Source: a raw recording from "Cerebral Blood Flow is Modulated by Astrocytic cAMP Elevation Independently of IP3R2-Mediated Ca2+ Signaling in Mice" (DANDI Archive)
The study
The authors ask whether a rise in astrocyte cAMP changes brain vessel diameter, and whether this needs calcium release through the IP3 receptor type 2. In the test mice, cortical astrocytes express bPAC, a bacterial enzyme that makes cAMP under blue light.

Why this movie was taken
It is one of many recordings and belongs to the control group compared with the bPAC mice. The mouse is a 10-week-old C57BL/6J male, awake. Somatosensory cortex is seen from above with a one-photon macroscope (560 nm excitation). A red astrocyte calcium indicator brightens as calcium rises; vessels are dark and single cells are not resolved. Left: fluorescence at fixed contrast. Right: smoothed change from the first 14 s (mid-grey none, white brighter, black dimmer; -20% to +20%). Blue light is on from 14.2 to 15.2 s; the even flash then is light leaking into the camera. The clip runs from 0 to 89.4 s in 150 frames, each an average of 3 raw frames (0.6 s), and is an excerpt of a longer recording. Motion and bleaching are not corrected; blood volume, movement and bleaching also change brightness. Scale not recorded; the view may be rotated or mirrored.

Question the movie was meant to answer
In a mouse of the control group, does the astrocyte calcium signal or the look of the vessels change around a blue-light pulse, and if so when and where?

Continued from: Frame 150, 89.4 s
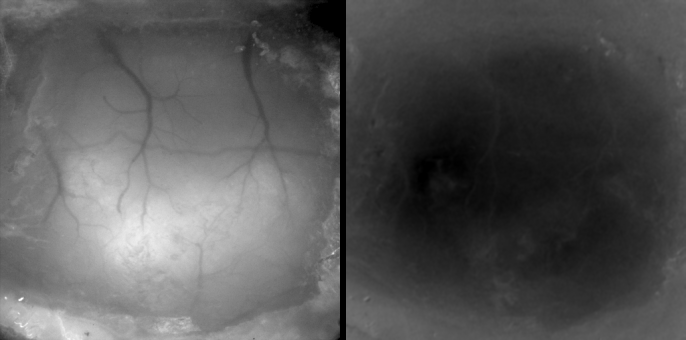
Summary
Cortical astrocytes tile the tissue and wrap its vessels. In other work, arousal noradrenaline raises their calcium through alpha-1 receptors [PMC6981284] and IP3-driven release from stores, while smooth muscle sets vessel diameter. Here astrocyte calcium probably cycled spontaneously. Cortex where the large vessels enter led the opposite half by about a second or less, which fits a shared drive better than a slow wave.

The indicator signal began about 10% below its early average and climbed in steps from 2.4 s. It peaked between 10.2 and 11.4 s at roughly 15% above, and was already falling when the blue light came on at 14.2 s. It then sank to about 15% below by 25-26 s. A partial recovery ended near 33.0 s. A second surge began after a false start at 46.2 s, peaked near 51.0 s at about 4% above (7% around the first large vessel), and was largely lost by 55.2 s. Brief bumps near 60, 65, 72, 82 and 87 s failed to grow. Tissue beyond the cortex followed these swings at a third to a half of their size, so blood volume or scattered light probably shaped them too. Sideways movement was negligible, and surface vessels kept their course and visible width.

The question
The movie answers partly. Astrocyte signal clearly changes around the pulse, but not in a way that can be assigned to it: the largest surge came about four seconds earlier, and the fall visible at 13.2 s continued after the light, with only a pause at 15.6-16.2 s. The lift at 14.4-15.0 s was mainly light leak, which hides any brief response. No lasting rise followed, and the surge at 51.0 s came some 36 s later.

The look of the vessels did change: lighter lines along the large vessels, almost absent at 13.8 s, appeared at 15.6 s, with absorption contrast about a tenth lower. Similar lines appeared at several times without light, so cause is unproven. In another awake recording of the same mouse, signal rose about 10 points within three seconds of a pulse, from a rise that had perhaps already begun; two other control mice showed no such rise. An arousal to the light in some trials is therefore possible. No measured vessel width stepped at the pulse by more than 2-3%; narrowing small enough to be blurred out cannot be excluded. Repeated trials aligned to the pulse, with behaviour, are needed.

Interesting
1. A disc of cortex beside the branching side vessel has a core that swings about a tenth less than its rim, in step with it: a bright ring at 13.2 s, a pale core in dark tissue at 41.4, 55.2 and 89.4 s. Dense indicator may buffer calcium, saturate or raise the resting signal there. The pattern is clear, the cause uncertain. Expression mapping, two-photon imaging and a calcium-insensitive fluorophore would test it.

2. Surges are unequal: the second rose about three quarters as far as the first from its own low, about 40 s later, and then came only bumps. Stores or receptors may be refractory, or the drive may weaken; blood volume or bleaching could also contribute. Confidence is low to moderate. Record pupil, movement and noradrenaline, including trials without light.

3. Lighter lines along large vessels lead the tissue: they were strongest at 45.6, 59.4, 64.2, 71.4, 81.0 and 85.8 s, each about a second before the tissue peaked, and thin dark lines followed the second surge at 52.2 s. They sit on the vessels without shift or width change, so less haemoglobin absorption, by volume or oxygenation, or an unresolved narrowing is likelier than movement. In other work large draining veins lose haemoglobin early in locomotion, before cortical blood volume grows [PMC11931294]. Confidence in the timing is high, in the cause low. Test with a plasma dye, haemoglobin imaging and behaviour.

